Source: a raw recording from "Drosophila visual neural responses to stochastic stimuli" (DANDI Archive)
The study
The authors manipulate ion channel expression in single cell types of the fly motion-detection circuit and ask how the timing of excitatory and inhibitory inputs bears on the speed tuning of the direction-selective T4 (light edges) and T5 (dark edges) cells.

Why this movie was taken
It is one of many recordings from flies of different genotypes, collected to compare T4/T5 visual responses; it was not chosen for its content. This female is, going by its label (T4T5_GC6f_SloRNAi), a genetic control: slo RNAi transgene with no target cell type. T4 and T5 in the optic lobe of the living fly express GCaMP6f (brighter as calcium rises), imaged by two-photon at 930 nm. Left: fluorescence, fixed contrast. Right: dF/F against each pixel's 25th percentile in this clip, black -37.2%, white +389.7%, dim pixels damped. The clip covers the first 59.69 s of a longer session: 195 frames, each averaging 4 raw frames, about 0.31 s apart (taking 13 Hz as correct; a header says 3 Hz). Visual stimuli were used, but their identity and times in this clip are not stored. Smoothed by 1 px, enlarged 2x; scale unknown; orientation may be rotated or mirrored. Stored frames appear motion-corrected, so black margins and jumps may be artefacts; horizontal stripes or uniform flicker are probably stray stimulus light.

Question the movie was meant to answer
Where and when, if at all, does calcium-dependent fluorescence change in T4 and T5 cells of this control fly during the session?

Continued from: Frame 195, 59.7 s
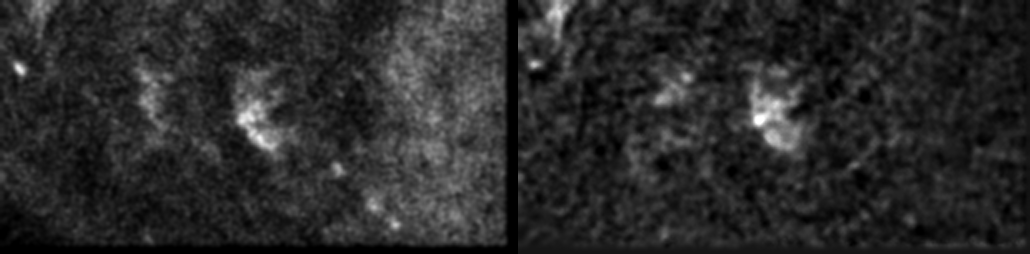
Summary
T4 and T5 dendrites compare excitatory and inhibitory inputs from neighbouring points in space, and their axons carry the resulting motion signals to the four lobula plate layers, each holding one preferred direction (PMC5582866). GCaMP6f reports the calcium that follows depolarisation. With no driver, Slo should be normal here.

Four curved bands at rest probably are those layers. Counted from the diffuse glow, activity falls into a repeating programme. After small local rises (0.6–6.2 s), the first band and the corner tissue respond (7.7–9.5 s), then a sweep runs along the second and fourth bands, away from the compact-spot end (10.2–12.3 s). The same two bands sweep the same way at 22.2–24.0 s. The first band lights as a column at 31.7–33.2 s, followed by a sweep in the opposite direction along the second and third bands (33.8–35.4 s) and an edge cluster (36.3–38.2 s). That reverse sweep recurs at 45.2–47.7 s. The column returns at 55.4–57.8 s and the first sweep at 58.2 s, still running when the clip ends. Between these the cells rest (about 16–20, 28–31, 39–43, 52–55 s).

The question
The movie answers most of it. Calcium-dependent fluorescence clearly changes, mainly as moving clusters in the bands, with further rises in corner tissue and fine neurites. The best evidence is at 11.4, 32.0–35.4, 45.5, 55.7–57.5 and 59.4 s, when intense signals appear in both views and exceed any displacement of the compact spots. The same arbors fire in the same order exactly 48.0 s apart (10.2–11.7 and 58.2–59.7 s), and a faint background glow, seen even without labelled tissue, rises at about 8–12, 32–36 and from 56 s and falls at about 20–27 and 46–51 s. Five other flies of this dataset show the same steps of light, with responses clustered around them. Visual drive is therefore very likely, though the stimulus itself is not stored. The cells are silent under both steady light levels and respond around the changes. Thin-process signals are less certain when tissue moved, as at 26.8 s. The diffuse region stays almost silent.

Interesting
1. The fourth band answers sweeps away from the compact-spot end (10–12, 22–24, 58–59 s), and the third answers sweeps toward it (34–35, 46–47 s), each several-fold more than the reverse. This looks like direct evidence of two oppositely tuned layers. The second band responds both ways, so it may mix layers or be driven by motion off its axis. Fairly sure of the selectivity, unsure of layer names. Test: edges in four known directions, mapping each band's tuning.

2. The column in the first band and the corner tissue with its curved neurites respond in the periods of rising light, and the thin straight process only while light is low or falling. The former may be mainly T4 cells and the latter T5. Moderately sure of the association, less sure of the cell types. Test: separate T4 and T5 drivers with timed light and dark edges.

3. The straight process stays bright from 49.8 to 51.4 s after the sweep has passed, then falls to rest within about a second, so its long signal reflects lasting input rather than slow clearance. Its connection to the bands is unknown. Test: volumetric imaging with sparse labelling.

